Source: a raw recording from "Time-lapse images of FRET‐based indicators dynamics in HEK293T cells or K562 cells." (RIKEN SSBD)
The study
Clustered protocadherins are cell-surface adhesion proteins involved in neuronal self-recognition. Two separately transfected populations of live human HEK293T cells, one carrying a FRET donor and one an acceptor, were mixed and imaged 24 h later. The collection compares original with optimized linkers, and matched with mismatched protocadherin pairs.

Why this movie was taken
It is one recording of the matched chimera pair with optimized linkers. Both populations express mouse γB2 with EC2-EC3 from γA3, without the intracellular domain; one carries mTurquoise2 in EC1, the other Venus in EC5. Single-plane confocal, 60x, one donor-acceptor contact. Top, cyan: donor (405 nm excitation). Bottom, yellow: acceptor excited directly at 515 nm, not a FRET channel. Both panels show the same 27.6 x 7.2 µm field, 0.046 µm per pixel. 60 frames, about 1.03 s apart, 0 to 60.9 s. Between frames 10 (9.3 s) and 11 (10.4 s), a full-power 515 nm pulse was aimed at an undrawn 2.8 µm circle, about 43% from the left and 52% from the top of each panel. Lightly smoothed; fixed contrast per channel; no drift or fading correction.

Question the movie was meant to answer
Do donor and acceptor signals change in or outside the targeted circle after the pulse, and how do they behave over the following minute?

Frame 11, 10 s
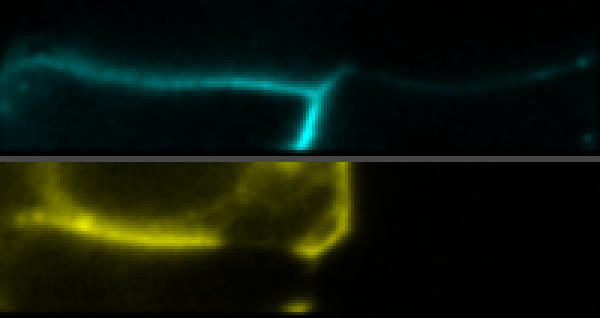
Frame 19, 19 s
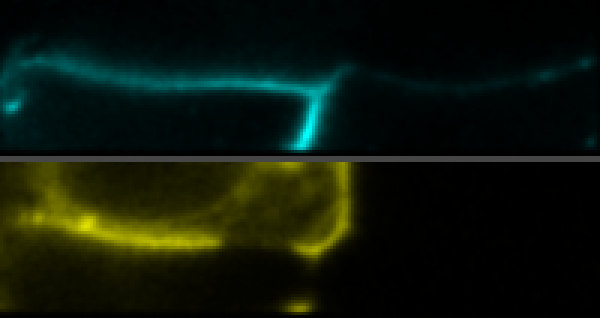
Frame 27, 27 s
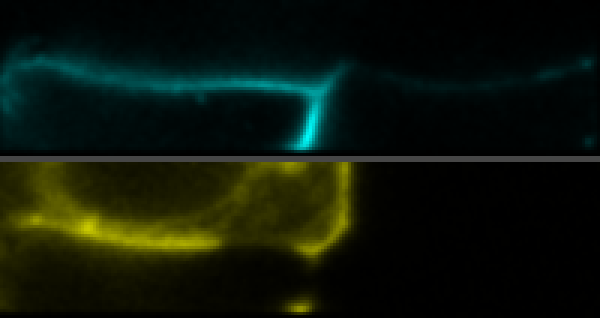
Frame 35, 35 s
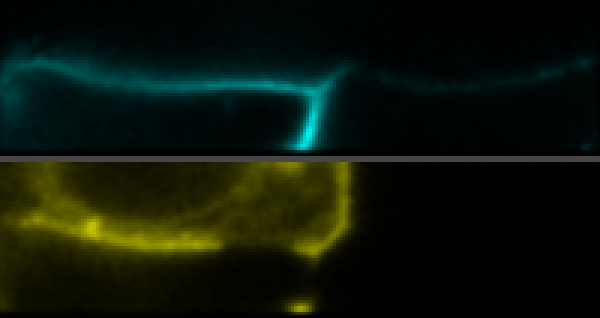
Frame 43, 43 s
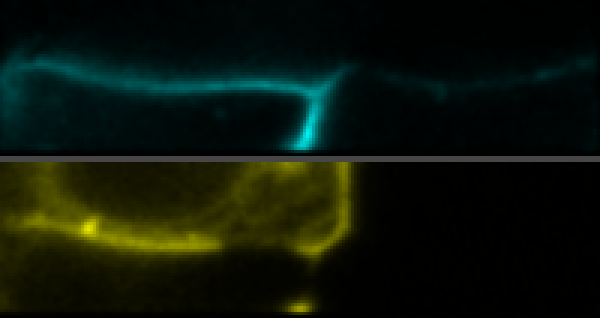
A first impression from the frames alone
Contact Venus is locked while Venus in the interior beside it refills. The Venus gap stays about 3.5 µm long with an abrupt far-end edge for 51 s. The strip just behind it climbs from about 28% to 44% of its starting level, mostly within 15 s. Two pools of one protein, less than a micrometre apart, therefore move very differently. The construct lacks its intracellular domain, so cytoplasmic anchoring through that domain cannot explain the fixed pool. Extracellular trans or cis assembly, or crowding in the cleft, is more likely. The refill is probably mixing within a connected ER, though strands moving into the strip could add to it. One mismatched recording also shows no Venus return, so trans matching may not be the cause.

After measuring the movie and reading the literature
Contact protein barely moves; nearby internal pool refills
After bleaching a stretch of fluorescent protocadherin at a cell-cell contact, almost no bright protein moved in along the contact for 50 seconds, while in three cells with enough protein inside, the internal pool about a micrometre away partly refilled.

The test that would settle the cause is missing: no opened movie bleaches a clean contact-free membrane. What substitutes exist lean against locking by matched adhesion. The contrast itself is real.

In the main movie the contact gap stayed at 0.14-0.18 of its starting Venus, and its peak above haze went from 0.093 to 0.064. Gap edges did not move. Their width depends on treatment: raw fits narrow, haze-subtracted fits widen by about one pixel or less, giving a diffusion coefficient of 0.0003-0.0005 µm2/s. About a micrometre inside, Venus rose from 0.30 to 0.45. Part of the first step may be Venus leaving a dark state, since haze outside the cell shows a smaller step in several movies, but the interior kept rising afterwards.

Across six contacts, five show no net return and one, a mismatched pair, a small rise from 0.13 to 0.175. Four of five fitted contacts stay near or below 0.002 µm2/s in every window; 190417_09 reaches 0.006 in a window containing a bright spot. The interior refilled in all three cells where it could be measured, most clearly in main and 190417_08 (0.19 to 0.44), least in 190330_01 (0.32 to 0.42).

Why the contact is nearly fixed is untested. The cytoplasmic domain is absent, so anchoring through it is excluded by design. Matched pairs show trans complexes through donor brightening, and a related truncated protocadherin builds ordered arrays at HEK293 contacts (PMC11830823). Tailless E-cadherin, in contrast, recovers quickly (PMC4728362). Against adhesion as the cause, both mismatched contacts are nearly as fixed, and an edge turning away from one of them keeps its bleach gradient, though a donor filopodium overlaps it. Other free edges fade unevenly, which hints at exchange but proves nothing. Slow movement over the whole surface remains a serious rival.

Single-plane imaging, light smoothing and threefold enlargement blur edges by a fraction of a micrometre and mix haze into both bands. They cannot make the interior rise while the contact fades. Out-of-plane membrane is unseen. Fifty seconds cannot exclude slower recovery.

The source paper, PMC8593154, used these bleaches to measure FRET. Its Figure 2d caption says Venus was plotted over time, so non-recovery is probably visible, but the text I read does not discuss mobility. What is left as new is a rough mobility limit, the contrast with the interior pool, and near-arrest at mismatched contacts.

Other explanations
1) Slow mobility of this overexpressed protein over the whole surface (Venus self-association, corrals, large ectodomain), independent of the contact: about 30%. For: both mismatched contacts and the frozen edge in 190415_02. Against, weakly: free edges in main and 190330_01 fade unevenly (end/post 0.85 at the field edge versus 0.67-0.68 near the contact; 0.96 versus 0.78), which could be exchange.
2) Crowding in the cleft without specific bonds: about 12%. For: covers mismatched contacts. Not tested.
3) Pulse photodamage or crosslinking: about 5%. Against: interior Venus in the same zone changes freely, and the edge stays sharp into the less exposed contact. Not tested directly.
4) Fading, drift, haze or smoothing producing the contrast: about 3%.
5) Interior rise wholly from Venus dark-state return: about 5%; a partial contribution to the first step is likely. Strand movement may add.

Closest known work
Nearest opened: PMC8593154, the source experiment; Venus plotted over time, mobility not discussed. PMC11830823 (passages opened): γB4 lacking its intracellular domain forms ordered zigzag arrays at HEK293 contacts; same kind of truncation, but EM structure of another isoform and no FRAP match. PMC4728362 (passages opened): tailless E-cadherin has about 31-35% immobile fraction and recovers fast; opposite outcome in a different family and cell type. PMC8901172 and PMC12157453: abstracts only. Left as new: a live mobility limit for tailless γB2-type contacts, the contrast with the interior pool, and near-arrest at two mismatched contacts.

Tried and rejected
Raw edge fits alone: in main they gave an unphysical negative D (-0.00098 ± 0.00027), so haze biases them. I refitted with haze subtracted and several windows, and withdrew the earlier claims of no edge broadening and of a bound of 0.001.
190417_09: the wide window gives D 0.005-0.006, narrower ones -0.0003 to 0.001; a bright spot lies inside the wide window. gB2-gB2_190330_05: up to 0.0023, and the edge shifts 5 px. 190417_08: edge shifts about 4 px.
Mismatched 190330_01, first judged by eye as frozen, measures a small rise: 0.13 to 0.175 raw, largest toward the rim (0.145 to 0.217) and 0.119 to 0.141 in the centre; slow inflow or haze from the refilling interior could give it.
Free edges and field-border replenishment in 190417_08 (0.72-0.76, flat away from the bleach) did not settle surface mobility. Searches for protocadherin FRAP found no direct match, weak evidence of absence.

